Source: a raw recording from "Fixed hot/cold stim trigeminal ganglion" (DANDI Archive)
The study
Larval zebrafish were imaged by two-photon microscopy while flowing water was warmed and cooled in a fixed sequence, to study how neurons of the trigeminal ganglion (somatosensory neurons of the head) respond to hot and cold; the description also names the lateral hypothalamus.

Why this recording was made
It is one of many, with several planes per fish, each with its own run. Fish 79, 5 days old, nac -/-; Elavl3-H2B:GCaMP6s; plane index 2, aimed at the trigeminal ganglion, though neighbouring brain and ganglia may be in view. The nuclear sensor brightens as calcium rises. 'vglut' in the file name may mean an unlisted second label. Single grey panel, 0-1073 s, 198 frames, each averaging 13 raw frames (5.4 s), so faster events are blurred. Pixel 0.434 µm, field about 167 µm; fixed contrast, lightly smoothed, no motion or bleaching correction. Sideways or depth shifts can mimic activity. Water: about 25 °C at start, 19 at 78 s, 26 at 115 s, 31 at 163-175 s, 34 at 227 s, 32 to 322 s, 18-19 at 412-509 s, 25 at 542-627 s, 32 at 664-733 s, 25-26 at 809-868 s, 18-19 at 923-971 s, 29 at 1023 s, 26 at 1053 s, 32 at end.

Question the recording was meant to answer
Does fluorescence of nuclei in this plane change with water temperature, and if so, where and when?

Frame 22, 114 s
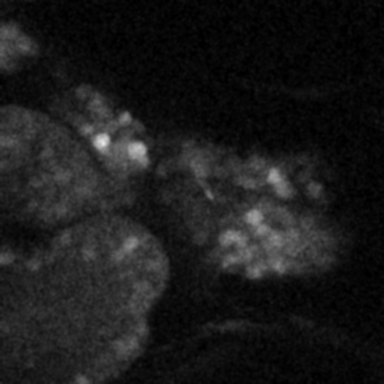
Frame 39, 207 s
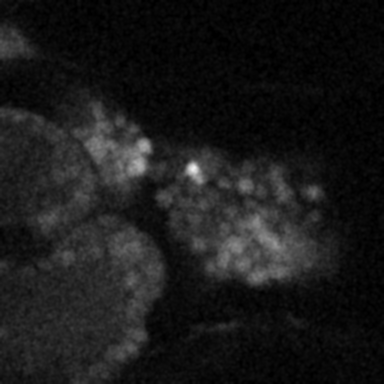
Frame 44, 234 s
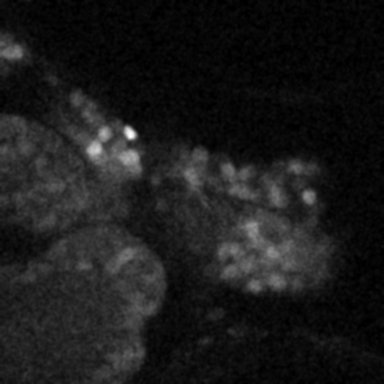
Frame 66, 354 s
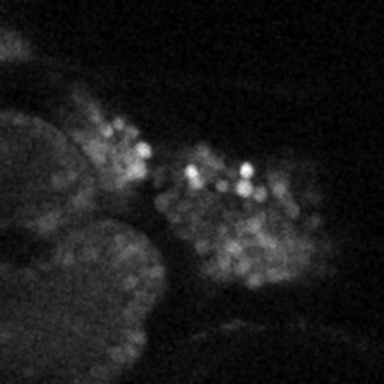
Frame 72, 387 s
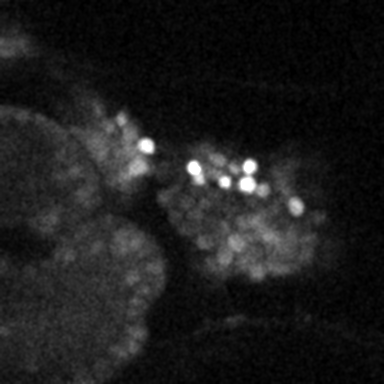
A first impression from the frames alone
One elongated nucleus flares in all three rewarmings from cold, next to cold-activated cells. Seen: flares at 98-103, 496-523 and 986-991 s at the same place and with the same flattened shape, as its cold-activated neighbours are dim. One episode began in the frame spanning the temperature turn (496-501 s), when warming was very small. Inference: it may detect warming from cold, or fire in rebound after inhibition or adaptation. It did not clearly flare in warmings that started at 25 °C or above, so ordinary warm sensing fits poorly.

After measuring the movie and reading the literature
One nerve cell flares as cold water rewarms
In one young zebrafish, one flattened cell nucleus in the head's sensory ganglion flared in 3 of 3 rewarmings from cold and in 0 of 3 warmings that started near 25 °C, but it also flickered in steady cold, so what triggers it is not known.

What is not tested comes first. This is one nucleus in one recording of one fish, with three events. Nobody varied the end temperature or speed of rewarming, paralysed the fish, or took a depth stack, and other planes of this fish were unavailable. The cause is therefore open.

What is seen: beside a pair of cold-activated cells in the trigeminal ganglion, a flattened nucleus about 6.3 x 3.4 µm flares in 3 of 3 rewarmings from 18-19 °C, at 98-109, 496-528 (with a dip) and 986-997 s, with the same outline. A scan of the whole field for signal peaking in all three rewarmings returns this spot alone; 1 of 13 shifted schedules returns any spot.

In 3 of 3 warmings that started at 25-26 °C it stayed dim. Temperature moves the tissue by up to 16 pixels, so I asked whether it was then merely out of focus. Matched on the distal ganglion, and again on tissue just beneath the nucleus, warming frames from 25 °C resembled the flare frames as well as the flares resembled one another, yet amplitude was 0.02-0.06 against flare peaks of 0.43-0.77. The highest value in any warming frame at or above 26 °C was 0.14 (frame 197).

Against a clean rewarming detector: it flickers in constant cold (0.06-0.33), with a bump at 479-485 s, and flare 2 starts at the temperature turn; in the first rewarming it stays near baseline for about 15 s of rapid warming. Delays were about 20 s, none, and about 10 s. Irregular firing in cold that stops near 25 °C remains a serious rival (30%), and a nucleus outside the main ganglion of another fish behaves somewhat like that.

It is probably not the pair's lower cell: compact frames match the flares locally at 0.81-0.83 with almost no flare signal. But the centres are 1-3 pixels apart and one transition is gradual, so about 12% remains.

Could processing have made it? One plane is a projection of nothing, but its optical thickness can merge stacked nuclei. Averaging 13 frames hides fast movement and spike timing; it cannot place flares in three rewarmings. Clipping does not explain the shape. Tissue jumps cut flares 2 and 3 short, so their ends are unreliable.

It appears in the main ganglion in 0 of 5 other movies (three fish). The nearest opened paper, on mouse skin fibres (PMC7272120), found warm-excited fibres weaker from a cold baseline. What would be new is one fish nucleus with the opposite preference. A history-dependent neuron is the best reading (about 50%); rebound, adaptation release and warm detection are inference. Modest interest.

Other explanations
1. Irregular firing driven by cold that stops near 25 °C, rewarming incidental: about 30%. For: activity in frames 83-93 before or at the turn; the burster in rec_16127448. Against: the largest amplitudes fall during warming, and flare 1 follows no cold hold.
2. Lower pair member seen at another depth or deformed: about 12%. For: centroids 1-3 px apart; gradual change of shape in frames 177-181; distal background matches compact frames a little less well (0.77-0.83 against 0.855). Against: just beneath the nucleus, compact frames 2, 153, 155, 166 and 175-176 match flare frames at 0.81-0.83, as well as flares match each other, yet E is 0.00-0.07.
3. Movement or struggle-linked firing: about 5%. For: flares 2 and 3 come just before the two largest plane changes. Against: no correlation with motion (rho = -0.03). Faster movement is averaged away, so not excluded.
4. Focus drift without activity: about 3%. Water changes move the tissue by up to 16 px, but the depth-matched frames argue against it.
5. Direct temperature effect on the sensor: under 1%; neighbours do not share it.

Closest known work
PMC7272120 (opened), mouse skin C-fibres: nearest. Same: warming from a cold (22 °C) and a warmer (32 °C) baseline compared in thermosensory afferents. Differs: warm-excited fibres responded only sparsely and weakly from 22 °C; cool-driven fibres were silenced. Left as new: one zebrafish ganglion nucleus with the opposite preference, if it is warm-driven at all.
PMC9946826 (opened in part), mouse cortex: same question about baseline; warm responses depend on absolute temperature. Differs: cortex.
PMC4843090 (not opened; opening only), insect thermosensory review: cooling-excited, warming-inhibited neurons; different animal.
PMC10624821 (not opened; abstract only), fly thermosensory ON transients: second-order neurons, either direction of change; different animal.

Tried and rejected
Regression on a rewarming regressor, 184-307 spots per movie: no spot above r = 0.45 anywhere; the target reached only r = 0.40, rank 2 in its movie, so the test is weak and does not favour the claim. Looser 3/3 rule: 8 spots passed in 4 movies; apart from the target they were slow cells active near 25 °C or baseline drifts. A stricter scan that recovers the known nucleus replaced it. Motion as predictor: no correlation. The E template was built partly from flare frames; the tip-minus-top index, also chosen after seeing the shape, gives the same p. The local depth region is dim, so its similarity separates only large shifts (about 0.5 when clearly out of plane). The 5.42 s frame clock in checks was corrected to 5.447 s.

